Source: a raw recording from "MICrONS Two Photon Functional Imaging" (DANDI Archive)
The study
Excitatory neurons in about a cubic millimetre of one male mouse's visual cortex (P75-81), where primary visual cortex meets three higher visual areas, were imaged over several days with a two-photon mesoscope. The tissue was later reconstructed by electron microscopy, to ask how visual responses relate to synaptic wiring.

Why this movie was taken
It is one routine clip of many, not chosen for its content, and may be uneventful. The mouse was awake and head-fixed on a treadmill, with stimuli shown to its left eye. Excitatory cells express GCaMP6, brighter when calcium rises with firing. Single greyscale panel: one plane 175 µm deep, field 4 of 4, 1000 x 620 µm, 1.67 µm per pixel. 192 frames cover 0-59.58 s, about 0.31 s apart, each averaging 3 raw frames, so brief events are blurred. Light smoothing, fixed contrast, gamma 0.8; no motion or bleaching correction; the picture may be rotated or mirrored. Screen: film excerpt to 3.8 s; sports video 3.9-13.9 and 14.0-23.9 s; film excerpts 24.0-34.0 and 34.1-44.1 s; rendered 3D scene 44.2-54.1 s; film excerpt from 54.2 s. Treadmill speed is 0.0 cm/s throughout; mean pupil radius is 11-16 camera pixels. Area borders are not marked.

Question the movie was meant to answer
Which cells change brightness, when, and is there any relation to the stimuli or the animal's state?

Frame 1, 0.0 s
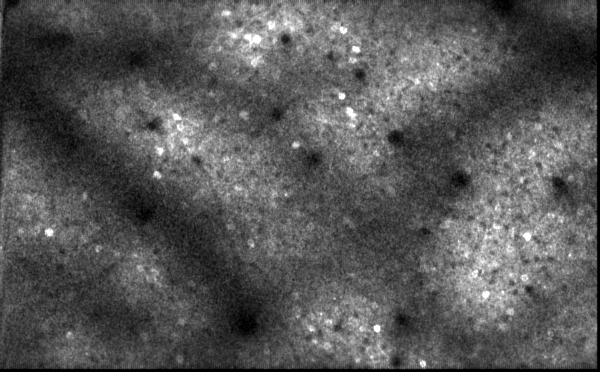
This is a sheet of layer 2/3 in awake mouse visual cortex, where excitatory pyramidal neurons combine input from layer 4, neighbouring pyramidal cells and other areas, and send their output to other cortical areas and deeper layers. When such a cell fires, calcium enters through voltage-gated channels and binds GCaMP6; the signal rises quickly but decays over several hundred milliseconds or more, so it reports bursts better than single spikes. The recording asks which cells respond as film, sports video and rendered scenes change, and whether arousal contributes.

At this moment the mouse is stationary with a film excerpt on the screen, and a sparse set of somata stands out from the neuropil, the diffuse glow of dendrites and axons. Several cells are rings, as in the close-up, because GCaMP is largely kept out of the nucleus; others look filled, which could mean high calcium, strong expression or indicator in the nucleus. One frame cannot separate these. Small dark spots are probably nuclei or unlabelled cells, and the larger dark holes probably vessels diving through the plane. The broad dark bands are probably shadows of surface vessels, so cells beneath them may look dim without being quiet.

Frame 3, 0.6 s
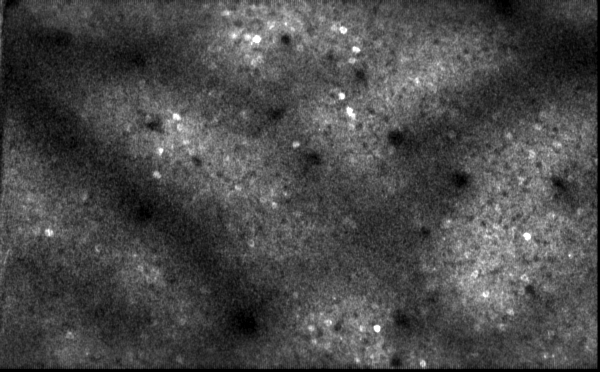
Calcium is falling across much of the population, as if the recording opened on the tail of a shared bout of activity. The neuropil dims over about 0.6 s in several separate patches, and some somata fade with it. The clearest is a pyramidal cell in the brightest patch that goes from looking filled to a dimmer ring, with most of the drop in the first 0.3 s. Its filled look at the start therefore probably reflected high calcium, with bright cytoplasm masking the nucleus. Neighbouring ring cells and the vessels keep their outlines, which argues against a large focus shift, though a small one could contribute.

The decline is not uniform: several intensely bright somata hold steady, suggesting sustained firing or strong expression, and one cell in the central patch appears to brighten. The film excerpt continues and the mouse is still, so neither a clip change nor running explains the drop; changing film content or arousal might.

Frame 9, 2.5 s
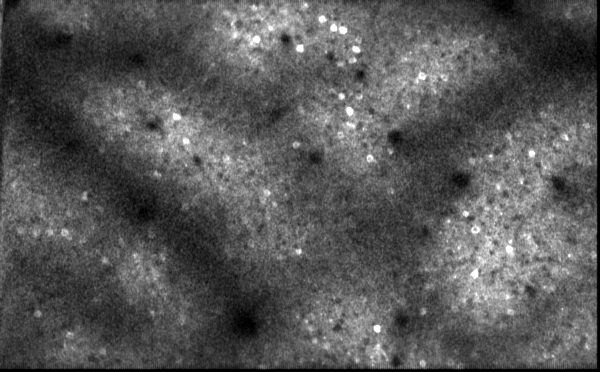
Shared activity recovers while firing passes between individual pyramidal cells, all within the same film excerpt. Neuropil climbs by about a fifth to a quarter from 0.6 to 2.5 s in every patch and more somata become active, so the opening fall was a brief dip.

In the bright patch beside the large vessels, one ring-shaped soma switches on by 1.2 s, a neighbour by 1.9 s, and a third goes from faint ring to bright and nearly filled at 2.5 s. Each jump takes about one frame, as expected when a burst loads the cytoplasm with calcium. The first two stay bright, so they probably keep firing, although slow indicator decay contributes.

Meanwhile the brightest soma in that patch fades from about 1.2 s and is nearly lost in the neuropil by 2.2 s. Its earlier steady brightness therefore reflected calcium, not just strong expression.

These staggered, opposite changes between neighbours, with vessels in place, argue against a focus shift. They fit sparse, cell-specific responses to changing film content on top of a common rise in drive, though spontaneous firing cannot be excluded from one pass.

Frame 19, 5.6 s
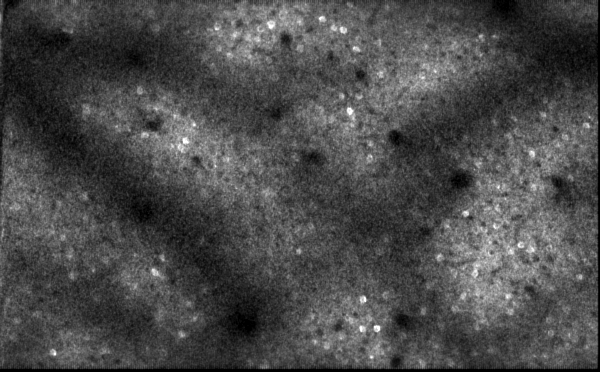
The population peaks late in the film and has already begun to quieten when the sports video starts at 3.9 s. In every patch neuropil and many somata reach a high at 3.1-3.4 s, then decline through 5.6 s. Several filled somata return to rings as calcium falls. A bright cell across the adjacent vessel shadow fades from about 4.1 s and is nearly lost by 5.6 s. This gradual loss fits reduced firing followed by slow calcium and indicator decay.

Against the decline, other cells turn on: near the lower edge, one soma brightens by 4.1 s and a second by 4.4-4.7 s beside a persistently bright cell. More appear in the lower-left tissue by 5.6 s. Vessels and nuclei keep their outlines, so focus movement does not explain the opposite changes.

The new recruits may be driven by the new clip, but the shared decline starts about half a second before it and so cannot be a response to it. Late film content or a change of internal state fits better; the mouse remains still, so running is not the cause.

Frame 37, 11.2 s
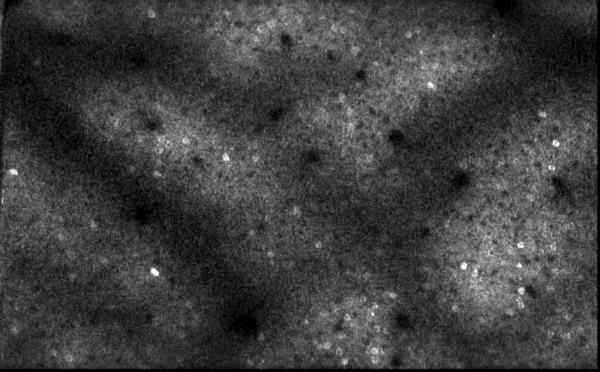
The active set keeps turning over within a single sports clip, so a clip change is not needed to switch cells on or off. In the large patch beside the vessels, few somata stand out at 7.5 s. Several fire by 8.4 s, two neighbours dominate at 9.4 s, and at least six are bright at 10.3 s as the neuropil briefly rises. By 11.2 s neuropil dims across all patches, to about four-fifths of its 5.6 s level, and most of these somata fade, but one at the patch's near edge stays bright. Shared input probably rose and fell on a longer decline while individual cells kept their own timing; changing video content or internal state could do this.

Durations differ between cells. One in the central-left patch lights up by 6.2-6.6 s and is still bright at 11.2 s, whereas a left-edge cell switches on only at 10.9 s. The brightest central soma and the lower-edge pair have faded, so the pair's "persistently bright" member was active rather than simply strongly expressing. The mouse remains still.

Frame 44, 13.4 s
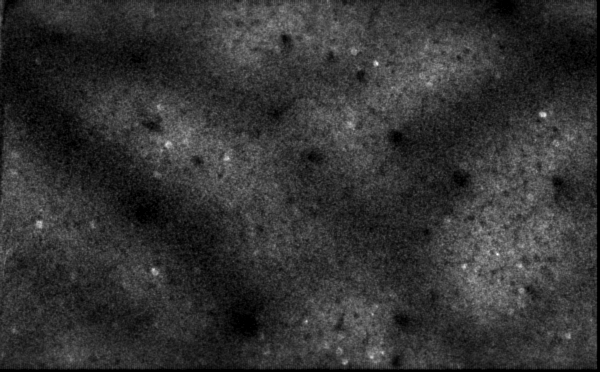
The population is sinking into a quieter state late in the first sports clip, with few cells recruited as others fall silent. Neuropil dims across several patches, suggesting less shared input, and most active somata in the large patch beside the vessels fade over 1-2 s. A bright pair near its far vessel is weak by 12.5 s, while the cell at its near edge holds until about 11.9 s and then falls stepwise to a faint spot by 13.4 s. The saturated lower-left cell also drops by 12.5 s. These gradual losses fit firing that stops at different times, followed by calcium clearance and indicator decay.

Against this decline, a central-left soma switches on by 11.5 s and stays visible, a soma in the upper tissue appears by 12.5 s, and two more brighten by 12.8-13.1 s, at the large patch's upper end and in the left tissue. Such opposite changes argue against bleaching or a uniform focus shift. The clip has not yet changed and the mouse is still, so its content or arousal are the likelier drivers.

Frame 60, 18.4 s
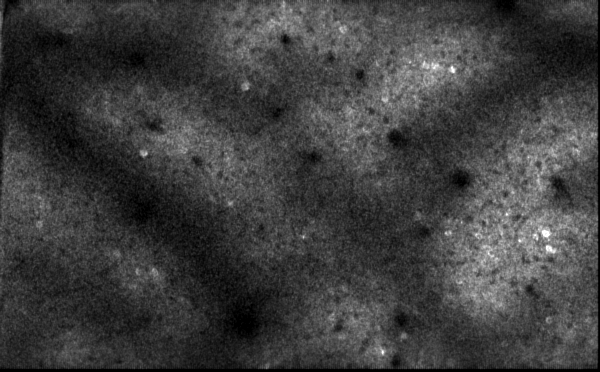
The population reaches its quietest level so far and then rebounds in a burst about 4 s into the second sports clip. The clip change at 14.0 s recruits few cells. Instead, neuropil and most of the remaining active somata dim through 15.0 s, so a new clip by itself does not drive a new set of cells. One pyramidal cell in the large patch fires against this quiet: a bright ring at 15.9 s, dimmer by 16.8 s and lost in the neuropil by 18.4 s, as expected for a burst followed by slow calcium decay.

Recovery starts by 17.5 s, when neuropil rises and somata light up in the upper and left tissue and at the lower edge. By 18.4 s a cluster in the large patch and a row of cells across the vessel shadow fire strongly. The burst reaches all patches but unequally: neuropil is up by more than half in the large patch and across its shadow, and by only about 15-25% in the lower-edge, left and central-left tissue. Such a regional bias suggests drive to part of the visual map or to one area, perhaps from video content, more than a uniform arousal effect; the mouse is still, and vessels stay in place.

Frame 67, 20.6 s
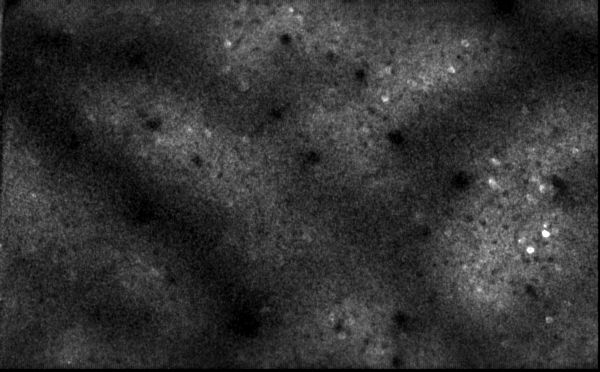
The shared burst peaks at about 19.0-19.3 s and then subsides within the same sports clip, leaving a few pyramidal cells active. At the peak, neuropil in the large patch and across its shadow stands about 70% above the preceding trough, but only about 20-40% above it in the lower-edge, left and central-left tissue; it then falls everywhere by 20.3-20.6 s. Common input that waxes and wanes mainly in one part of the field would do this. The pupil is slightly wider than in the preceding 6 s, so arousal may add to it.

Individual cells join at different times. Beside the far vessel of the large patch, a soma and a thin process, probably one of its dendrites, light up at 18.7-19.0 s; the process is already less distinct at 19.3 s while the soma stays bright, probably because a thin process clears calcium sooner. A neighbour of the brightest soma switches on at 19.0 s, and two cells near the opposite vessel are bright by 19.3 s.

Most of these late recruits dim as the neuropil falls, and the brightest soma's earlier partner is lost by about 20.0 s. The brightest soma and its new neighbour stay near saturation, suggesting continued firing or slow calcium clearance after a strong burst. In the upper tissue, one soma brightens only at 20.6 s, against the decline.

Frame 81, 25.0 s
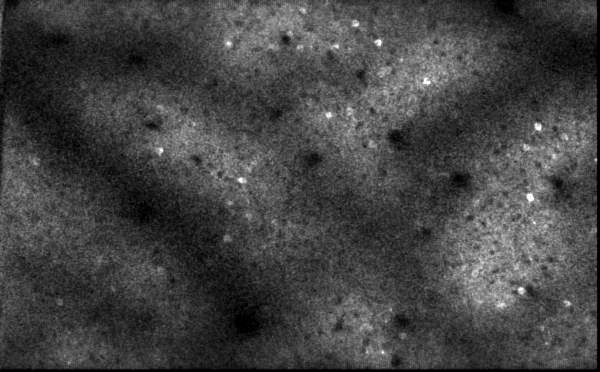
The population falls into another trough, then a largely different set of pyramidal cells fires as the film excerpt begins at 24.0 s. The large patch's two brightest somata dim to rings by 22.1 s; the newer one is nearly lost by 22.8 s and its partner by 24.3 s. Such gradual loss fits firing that had largely stopped, followed by slow calcium clearance and indicator decay. Neuropil stays low through 23.7 s.

In the very frame of the switch, a soma across the vessel shadow and one in the upper tissue brighten sharply, and a soma at the large patch's upper end, active for some seconds, steps up. Neuropil then climbs by about a third between 23.7 and 25.0 s in all patches and many more somata light up. Near the far vessel, one goes from barely visible to nearly saturated within 0.7 s.

This spread and timing suggest a response to the new film, unlike the weak recruitment at 14.0 s, so clip content may matter more than the switch itself. However, the earliest cells rise so close to the switch that the rebound may already have been starting, and arousal remains possible; running does not.

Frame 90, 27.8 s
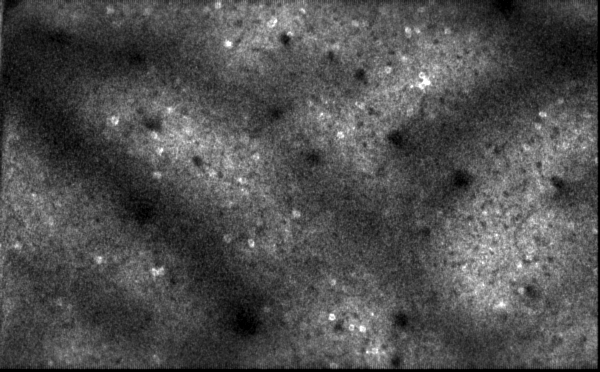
Activity moves from the cells that fired at the film's start to another set, so the response evolves within the excerpt. Neuropil reaches a plateau at 25.3 s and holds it to 27.5 s, so shared input stays raised while the firing cells change. The nearly saturated soma near the far vessel of the large patch fades to background by 27.8 s, and two bright upper-tissue cells also weaken, consistent with less firing followed by calcium clearance.

New cells join in sequence. In the central tissue, a dim ring-shaped neuron outshines its neighbour by 26.2 s and stays bright. Near the lower edge, one soma lights up by 26.8 s, another by 27.5 s and two neighbours by 27.8 s; a left-tissue pair also strengthens. Such staggered timing fits cells driven by different film features.

From 27.5 to 27.8 s, neuropil brightens in several patches and many rings appear together, suggesting a new rise in shared input. Vessels and nuclei keep their outlines through this step, so the brightening is physiological rather than a change of focus. Arousal remains possible; the mouse is still stationary.

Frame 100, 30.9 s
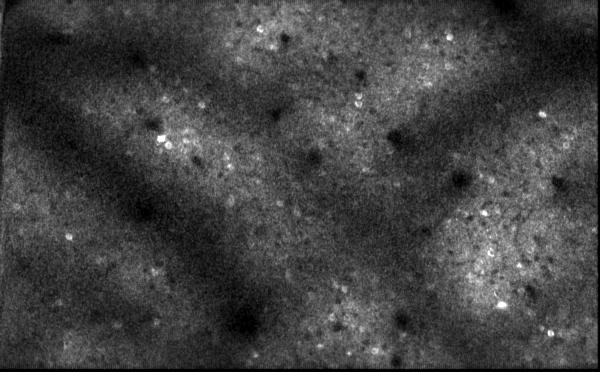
The rise in shared input that began at 27.8 s develops into a population burst lasting about 2 s, then subsides within the same film excerpt. Neuropil brightens across separate patches by 28.4 s, peaks at 29.0-29.3 s and dims widely by 30.9 s. The pupil is at its widest so far over these seconds, so a moment of arousal may have helped, although film content could have caused both.

Pyramidal cells change partway through the burst. The lower-edge group and the bright central cluster fade by 29.3 s while neuropil is still high, so firing in these cells does not simply track the common input. By then, two adjacent ring-shaped somata in the central tissue and a left-tissue cell have switched on. In the central-left patch a tight group of at least five somata lights up between 28.7 and 29.3 s; two touching cells remain bright at 30.9 s while the others fade. Such close timing suggests shared input or similar tuning. One large-patch soma joins earlier, at 28.4 s, and remains bright.

As neuropil falls, cells at the large patch's upper end and lower side brighten, probably with fresh bursts. Film features could set this sequence; the mouse remains stationary.

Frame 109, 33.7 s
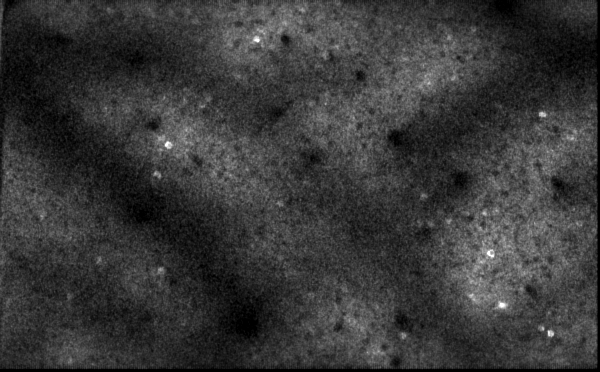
The population sinks into another trough near the end of the film excerpt, with only a few pyramidal cells still strongly active. Neuropil dims across the patches, the central ring-shaped pair is weak by 31.8 s and lost by 32.4 s, and most lower-edge cells fade too. Low activity also came late in both sports clips, so adaptation within a clip is possible, but so is a slow arousal rhythm.

Firing still shifts between neighbours. In the central-left patch, the two touching somata that came on together in the burst now part ways: one fades from 31.5-31.8 s and is much weaker by 33.7 s, while the other, which had thinned to a ring, refills to saturation at 32.1-32.4 s, probably with a second burst. Cells that join the same population event can thus still fire on their own schedule. A large-patch ring strengthens by 31.8 s and persists beside another long-active soma. Against the decline, an upper-tissue cell switches on abruptly at 33.1 s, and one bordering the vessel shadow becomes visible.

Vessels and nuclei keep their outlines, so the losses reflect falling calcium rather than a change of focus.

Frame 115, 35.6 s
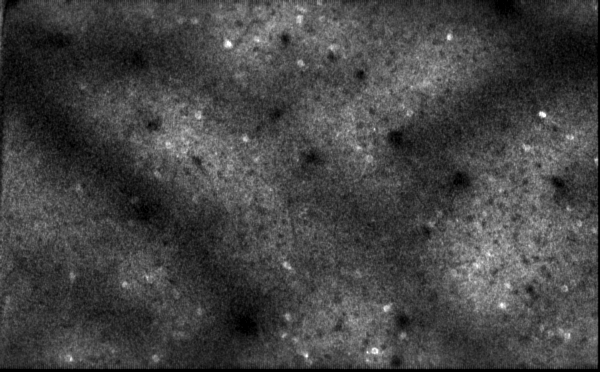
The network leaves its trough almost as soon as the new film excerpt begins at 34.1 s, and a largely new set of pyramidal cells fires. A soma bordering the vessel shadow and one in the upper tissue light up by 34.3 s; by 34.6 s neuropil has risen in all patches, most at the lower edge, and more somata appear there and in the lower-left and upper tissue, one of them nearly saturated. This delay fits visual input plus indicator rise time. The shared rise is brief: neuropil falls back part of the way by 35.2 s before rising again at 35.6 s, so a short onset-like response seems to be followed by a second rise. With the similar rise after 24.0 s, it strengthens the case for film-onset responses, though a rebound from low activity or arousal could coincide.

The outgoing set declines more slowly: the saturated central-left ring and the large-patch ring fade from about 34.6 s, probably as firing stops and calcium clears. The upper-tissue cell that started early brightens further by 35.2-35.6 s, suggesting renewed bursting. Vessels stay in place, so the new cells were recruited rather than brought into focus.

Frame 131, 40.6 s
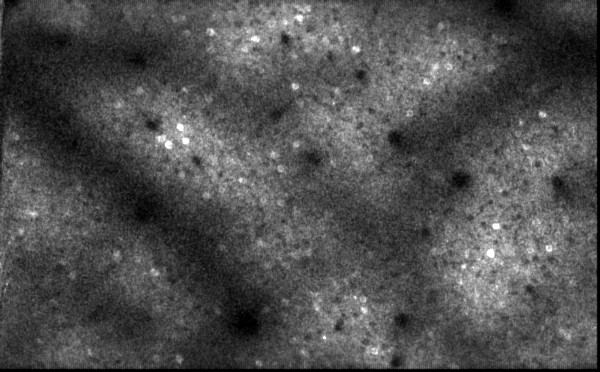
The population fires in two waves within one film excerpt, and the cells taking part only partly overlap. Neuropil rises across separate patches by 36.5 s, dims to a trough at about 38.4-39.0 s and recovers through 40.6 s. This mid-clip trough and rebound weaken the earlier suggestion that troughs reflect adaptation late in a clip; film content or fluctuating arousal fits better, with the mouse still stationary.

One large-patch pyramidal cell joins both waves: barely visible at 35.6 s, it saturates by 36.5 s, thins to a ring by 39.0 s and fills again by 39.6 s, as expected if calcium partly clears before a second burst. A central pair near a vessel fires strongly only in the first wave. A small large-patch soma peaks at 38.1 s, as neuropil falls.

The tight central-left group is active again. The cell that outlasted its neighbour in the previous film is bright in the first wave and still visible in the trough, and by 40.6 s four members are bright together. Repeated joint activity in so small a group suggests shared input or tuning. These opposite changes occur with vessels in place, so they reflect firing rather than focus.

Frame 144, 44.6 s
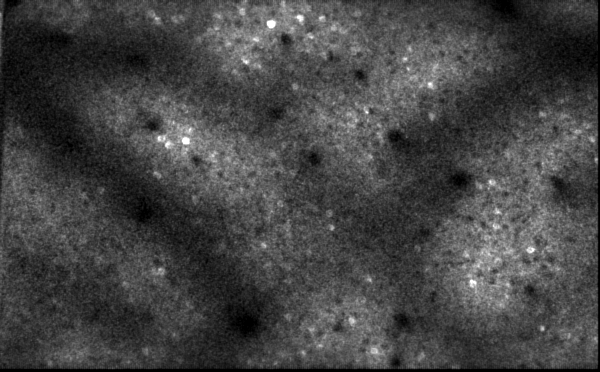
The second wave peaks late and ends as a staggered handover as the screen changes to the rendered scene at 44.2 s. Neuropil keeps rising to 42.7-43.0 s, its highest since the opening seconds, then falls widely by 44.6 s, so shared input declines before the film ends. The pupil stays small through this peak, so wide-pupil arousal is not needed for strong shared activity.

In the large patch, the saturated pyramidal cell from both waves thins to a ring by 41.8 s and is nearly lost by 44.0 s. A faint ring nearby saturates by 42.4 s and stays so through 44.0 s, suggesting sustained bursting, then dims. An upper-tissue soma is strongly active by 42.4 s and still is at 44.6 s. Most of the central-left group weakens, but one member brightens again at 44.6 s, so its members do not share one drive throughout.

At 44.6 s, a lower large-patch soma lights up and a pair appears near the vessel, but neuropil has not risen, unlike at the same delay after 34.1 s.

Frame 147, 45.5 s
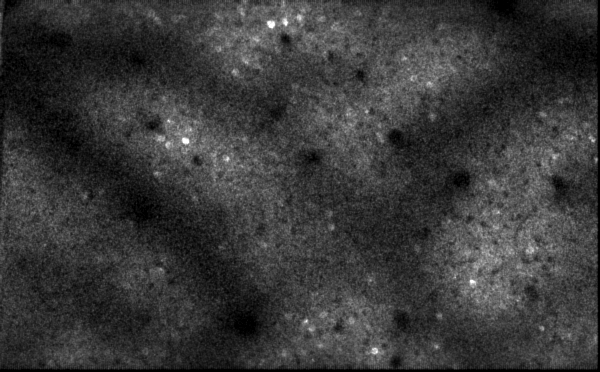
The rendered scene recruits only scattered pyramidal cells in its first 1.3 s while shared activity keeps falling. Neuropil dims across most patches through 45.5 s, whereas it was rising by this delay after the film onsets at 24.0 and 34.1 s. As with the weak recruitment at 14.0 s, a clip change alone does not seem to be enough to drive the population. Film content may matter, but arousal could also differ; the mouse is still.

A lower-edge soma strengthens into a bright ring by 44.9 s. By 45.2 s, another lower-edge cell, a cell beyond the central-left group and a close neighbour of the saturated upper-tissue soma have switched on. These few may respond to the new scene or fire spontaneously.

The saturated central-left member and the lower large-patch soma stay bright, suggesting continued firing or slow calcium clearance. The large-patch ring fades, and the pair near the vessel weakens by 44.9 s, suggesting a brief burst.

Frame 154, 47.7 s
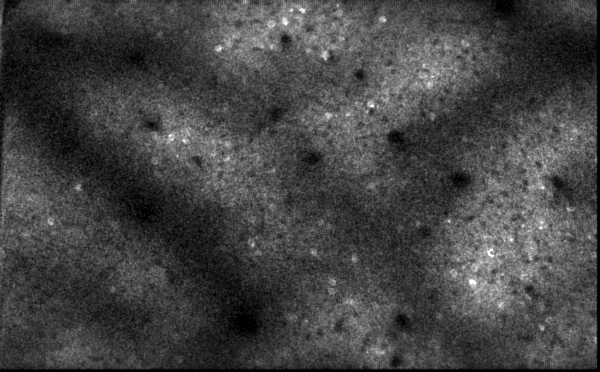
The network passes through its trough and begins to rebound about 3 s into the rendered scene. Neuropil stays low through 46.8 s, begins rising at 47.1 s and by 47.7 s is brighter by about 10-25% in separate patches, least at the lower edge. Like the burst in the second sports clip, this begins well after the switch, so evolving scene content or an arousal fluctuation explains it better than scene onset; the mouse remains still.

The outgoing set winds down first: the lower-edge cells and the saturated central-left cell fade by 46.8 s, as expected when firing stops and calcium clears. A left-tissue cell fires during the quiet, bright at 46.8 s and only a ring by 47.7 s.

Recruitment is then staggered. A cell beside the vessel shadow and several in the upper tissue strengthen from 47.1 s. At 47.4 s a large-patch ring lights up within one frame; it is the cell that joined both waves of the previous film, so it takes part in several shared events. The lower large-patch soma, much weaker at 46.8 s, is bright again by 47.7 s, suggesting a second burst.

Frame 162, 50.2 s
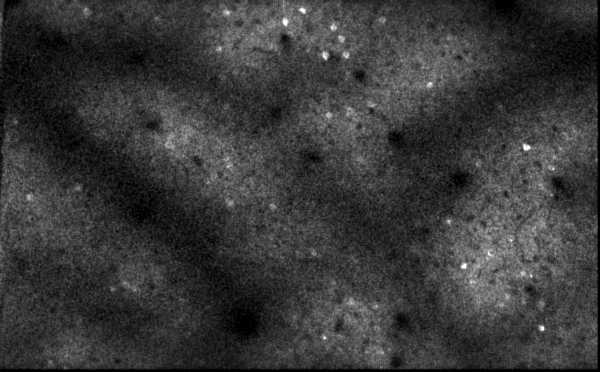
The rebound matures into a population burst of roughly 2 s within the rendered scene, then shared activity falls while some pyramidal cells keep their calcium high. Neuropil stays high across separate patches to about 49.3 s and dims widely by 50.2 s.

Recruitment continues throughout the burst. One upper-tissue soma saturates by 48.7 s and several neighbours join at 49.0 s, when a cell across the vessel shadow also switches on sharply. At the large patch's upper end, a soma appears at 48.7 s and saturates by 49.3 s, suggesting repeated firing. The lower large-patch soma declines gradually from about 48.4 s, while a different cell nearby lights up at 49.0 s and the large-patch ring weakens.

The upper-tissue group and upper-end soma outlast the neuropil peak, through continued bursting or slow calcium clearance. Scene content or arousal could drive this; the mouse is still. Vessels and nuclei stay in place, so the late losses reflect falling calcium rather than focus.

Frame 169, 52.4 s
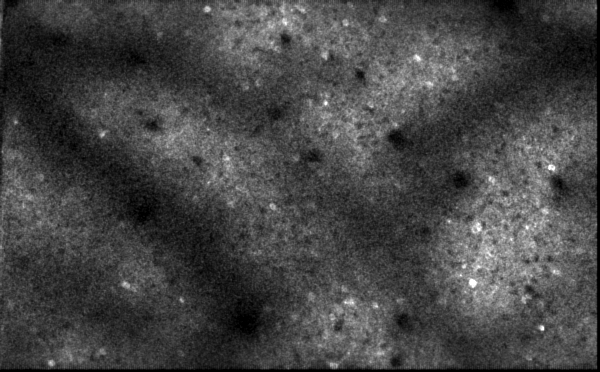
The previous burst winds down, and a second rise in shared input begins about 8 s into the rendered scene. Neuropil stays fairly low through 51.8 s, then brightens by about a third by 52.4 s across separate patches. With no scene change and the mouse still, evolving content or fluctuating arousal could drive this.

Individual pyramidal cells switch before the neuropil rises. Beside the far vessel, a faint soma saturates within one frame at 50.5 s, while the large patch's upper-end soma fades over about 2 s, contrasting a burst's rapid calcium rise with slow clearance and indicator decay. The first cell thins to a ring by 52.4 s.

Lower down, the soma that fired at 44.6 and 47.7 s is nearly back to background at 51.2 s, then refills to saturation by 51.8 s, a third burst, while its neighbour weakens. Another ring strengthens at 52.4 s. Most of the upper-tissue group also fades. These opposite, staggered changes occur with vessels in place, so focus movement does not explain them.

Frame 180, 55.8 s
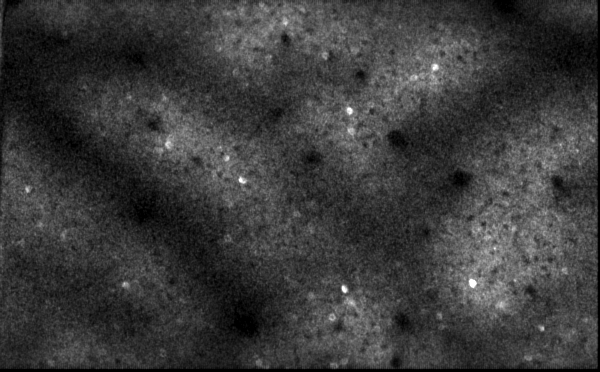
The second burst in the rendered scene is brief, and the film excerpt that begins at 54.2 s recruits selected pyramidal cells without a population-wide rise. Neuropil peaks near 53.0 s, falls by 53.7 s and, despite the new film, is dimmer still in the large patch at 55.8 s. This weakens the earlier case for a general film-onset response; specific content, arousal or recent activity may decide whether the network follows.

The large-patch ring seen at 52.4 s strengthens at 53.0 s, dims, brightens again by 54.3 s and is lost by 55.8 s, while a filled neighbour fades more steadily. The saturated lower soma dips at 53.0-53.7 s, then refills, suggesting renewed bursting.

After film onset, a central-left soma brightens sharply by 55.2 s beside one active since 53.0 s. By 55.8 s, two central cells and one in the upper tissue have switched on, and a lower-edge cell already active at 53.7 s saturates. These may be film-driven, but spontaneous firing remains possible.

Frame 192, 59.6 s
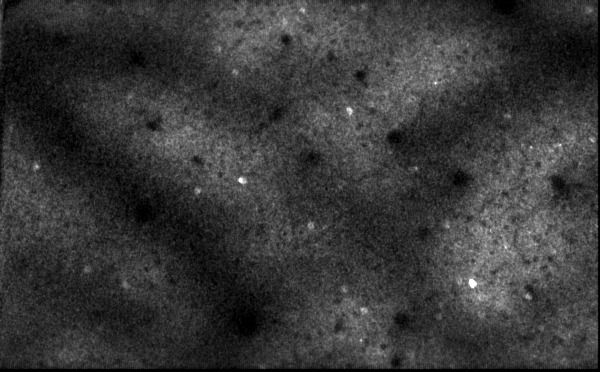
The network stays largely quiet through the rest of the film excerpt, while a few pyramidal cells fire in turn. Neuropil rises slightly at 56.5 s, dims by 57.1 s and stays low through 58.3 s. It recovers only modestly by 59.6 s, mainly in the large patch, so this film still evokes no population burst.

In the central tissue, a soma beside the persistently bright cell saturates by 56.5 s and fades over about 2 s, while another nearby peaks at 57.1 s. The saturated central-left soma dims by 57.7 s, then refills at 59.0 s, suggesting a second burst. The lower-edge cell fades gradually, but the large patch's lower soma stays saturated, probably still bursting. New somata appear in the central and left tissue by 59.0 s. Fine bright points at 59.6 s may be dendrites of active cells out of plane.

Across the minute, cell-specific turnover is clear, but stimulus and arousal effects remain unseparated; running is excluded because the mouse never moved on the treadmill.

